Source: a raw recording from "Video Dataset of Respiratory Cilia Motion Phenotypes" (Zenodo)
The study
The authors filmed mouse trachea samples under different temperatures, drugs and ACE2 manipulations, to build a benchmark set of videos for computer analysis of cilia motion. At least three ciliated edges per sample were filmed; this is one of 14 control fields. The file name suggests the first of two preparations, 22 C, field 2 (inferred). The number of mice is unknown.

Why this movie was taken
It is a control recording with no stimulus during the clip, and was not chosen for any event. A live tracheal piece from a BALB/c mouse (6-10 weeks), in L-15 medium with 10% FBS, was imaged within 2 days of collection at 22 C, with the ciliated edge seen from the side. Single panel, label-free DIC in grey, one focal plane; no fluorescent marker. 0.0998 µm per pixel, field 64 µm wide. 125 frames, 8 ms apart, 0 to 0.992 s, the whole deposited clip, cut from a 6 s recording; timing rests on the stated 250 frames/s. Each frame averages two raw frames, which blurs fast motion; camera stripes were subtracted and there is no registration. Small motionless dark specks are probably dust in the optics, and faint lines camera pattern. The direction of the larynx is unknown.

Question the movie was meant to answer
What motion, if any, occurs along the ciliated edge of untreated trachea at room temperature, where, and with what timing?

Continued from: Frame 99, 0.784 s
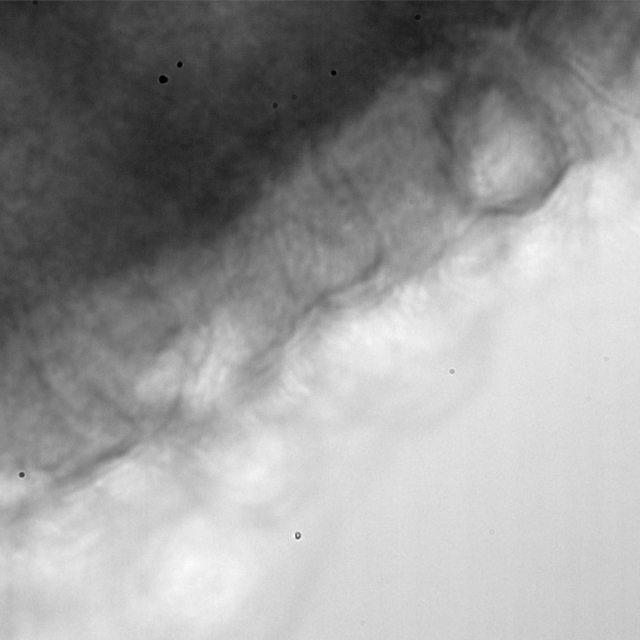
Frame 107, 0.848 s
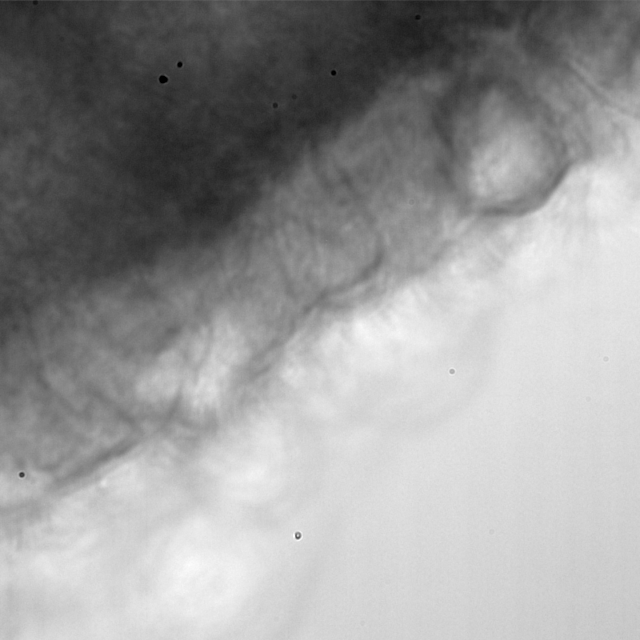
Cilia at the far end of the edge rise out of their low bend, probably as sliding passes back to dyneins on the opposite side of each axoneme. The flat band of 0.784 s gives way to short, nearly upright shafts by about 0.808 to 0.824 s, which soften by 0.848 s. By then the arrangement resembles that of 0.680 s, 168 ms earlier, so the cycle stays near 6 Hz, and shafts can look upright at more than one moment within it.

Just below the pale patch, curved streaks lie low along the surface by 0.840 to 0.848 s, while separated shafts on its other side blur, so those neighbours remain out of step. Next to the rounded cell, the dark streak breaks up by about 0.824 to 0.840 s into a paler fringe with fine slanted shafts. The arrangement at 0.848 s resembles that near 0.544 s, about 300 ms before, just ahead of the last broad dark patch, which again points to one slow cycle.

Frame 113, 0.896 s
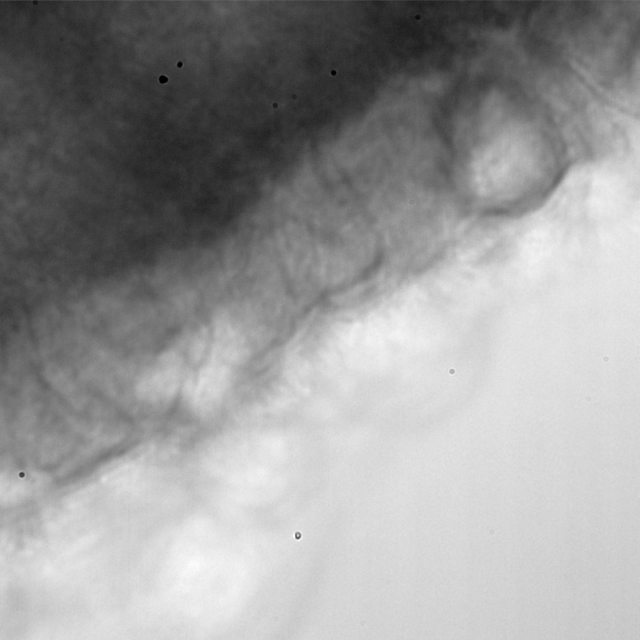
Cilia next to the rounded cell enter another dense pose, and its timing confirms that they beat more slowly than their neighbours. The pale fringe there darkens into a broad patch again by 0.856 to 0.880 s and stays dark to 0.896 s, while the cell holds still. The pattern at 0.896 s matches that at 0.608 s, 288 ms earlier. The narrow streak in between, near 0.740 s, is a different pose, so the dark phases about 140 ms apart are two stages of one cycle of roughly 290 ms, about 3.5 Hz.

Just below the pale patch, cilia rise from their low bend, probably as dynein activity switches sides: the curved streaks last until about 0.872 s, then give way to short slanted shafts. Beside the patch, a comb of fine shafts returns by 0.888 to 0.896 s, about 104 ms after 0.784 s, so its beat of about 9.6 Hz holds. At the far end, shafts reappear in an arrangement last seen about 176 ms earlier, as expected for a beat between 5 and 6 Hz.

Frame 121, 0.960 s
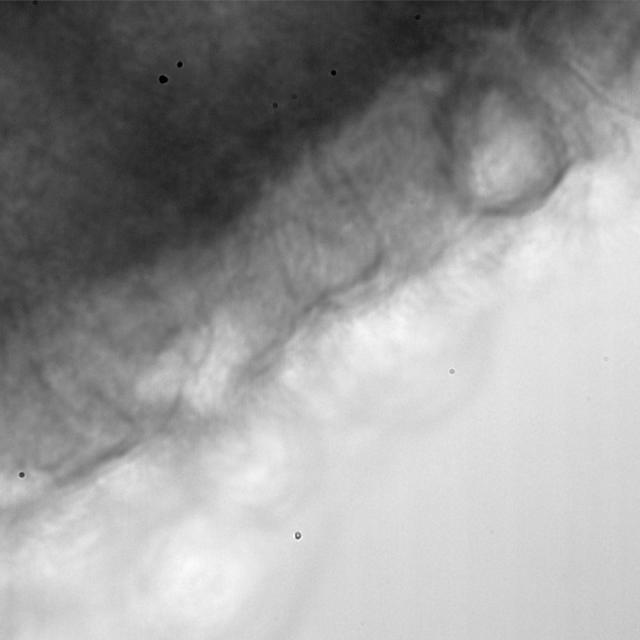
Cilia next to the rounded cell release their dense pose again, so the slow rhythm holds for another turn. The dark patch persists to about 0.936 s, and by 0.952 to 0.960 s fine slanted shafts and a paler fringe replace it, while the cell stays put. The broad patch last dispersed in the same way near 0.664 to 0.672 s, about 288 ms earlier, in keeping with 3.5 Hz.

Beside the pale patch, cilia open into distinct, curved, nearly parallel shafts leaning toward the far end at 0.920 to 0.928 s, then blur by 0.952 to 0.960 s, probably as dynein activity changes sides. The same far-leaning row stood there near 0.096 s and has come round eight times since, so each cycle lasts about 104 ms on average, or 9.6 Hz. At the far end, dark shafts give way to a flatter band by 0.952 s, as near 0.784 s about 176 ms earlier, so cilia there have probably bent low again.

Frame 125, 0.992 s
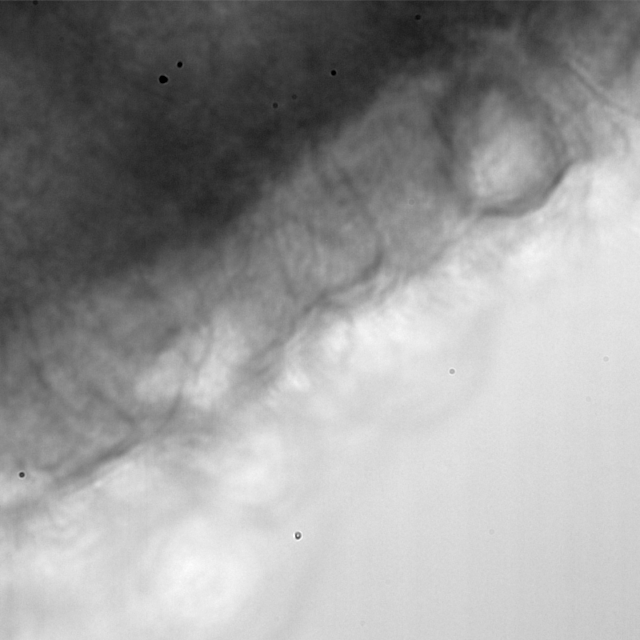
Cilia beside the pale patch are still mid-stroke as the clip ends, with dyneins probably shifting the bend along each axoneme. The blurred shafts of 0.960 s open into long, curved, nearly parallel shafts by 0.976 s, which become shorter streaks by 0.984 to 0.992 s. They slant differently from the far-leaning row of 0.928 s, and a similar comb stood there about 110 ms earlier, so this is the next stage of the same cycle. Toward the rounded cell, a comb of short shafts stands out at 0.976 s, leans by 0.984 s and lies closer to the contour by 0.992 s, a flattening within about 16 ms that matches the pose 128 ms before.

Over this second, the untreated epithelium kept every visible group of cilia beating, each at its own rate: about 9.5 Hz beside the pale patch, 7.7 Hz in the next stretch toward the rounded cell, 3.5 Hz close to that cell, and 5.6 Hz below the patch and at the far end. Groups at such different rates cannot share one metachronal wave. The effective stroke, and hence the transport direction, remains unresolved.

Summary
Multiciliated cells in this airway lining beat their cilia throughout the second. The body of the epithelium, including a rounded cell about 12 µm across that bulges into the lumen, stayed still. In such cilia, dyneins use ATP to slide microtubule doublets, and restraint of the sliding makes bends; activity probably alternates between sides of the axoneme to reverse the stroke. Beside the pale patch, shafts swept one way by 0.088 s and were reversing by 0.136 s; the far-leaning row then returned about every 104 ms, from 0.096 to 0.928 s. The next stretch toward the rounded cell repeated every 130 ms. Just below the patch, cilia alternated between low and upright poses about every 180 ms, and the far end took 170 to 180 ms. Next to the rounded cell, one cycle took about 290 ms and passed through a broad and a narrow dark pose. Beating was continuing at 0.992 s.

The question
The movie answers most of this. Untreated cilia beat at 22 C along most of the visible edge, because shafts reverse while cell borders hold still (0.048-0.136 s). The timing differs by place: about 9.5 Hz beside the pale patch, 7.7 Hz in the next stretch, 3.5 Hz close to the rounded cell, and 5.6 Hz below the patch and at the far end. One second and 8 ms sampling leave an error of roughly half a hertz, and only about three cycles were seen at the slowest place; all rates rest on the stated frame rate. No place beats near the 12.6 Hz reported for mouse trachea at 22 to 24 C (PMC4199259). Two other control fields from this study have a similar patchwork, mostly 3 to 8 Hz. The movie does not identify the effective stroke or the transport direction, and such different rates rule out one metachronal wave locked along this edge.

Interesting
Four beat frequencies, from 3.5 to 9.5 Hz, sit within about 60 µm of one edge, and the changes from 9.5 to 7.7 Hz and from 7.7 to 3.5 Hz each occur over only a few micrometres. Each cell may set its own rate, through its own ATP, calcium or cyclic nucleotide levels, with coupling too weak to pull neighbours together. In the zebrafish nose, frequency patches also match single cells better than the rest of the carpet (PMC9940908). Confidence is high for the patches and moderate for single cells as their cause. A membrane label with the same recording would test it.

Cilia next to the rounded cell were slowest. Local damage or load from the swollen cell could slow them, but equally slow stretches occur in another control field without an obvious link to such a cell. Confidence is low. Frequency maps around many such cells, with a viability dye, would separate these.

In each cycle the visible pattern moved toward the far end beside the pale patch, but toward the rounded cell in the next stretch. This may be the better-focused half of each stroke, or a short phase lag within one cell; it does not give the transport direction. Confidence is moderate for the drift and low for its cause. Several focal planes and tracer beads would settle it.

Faint arcs in the lumen stayed roughly in place from 0.000 to 0.992 s. They may be tethered mucus or out-of-focus tissue, so their stillness does not show failed transport. Confidence is low. A mucin stain could distinguish them.

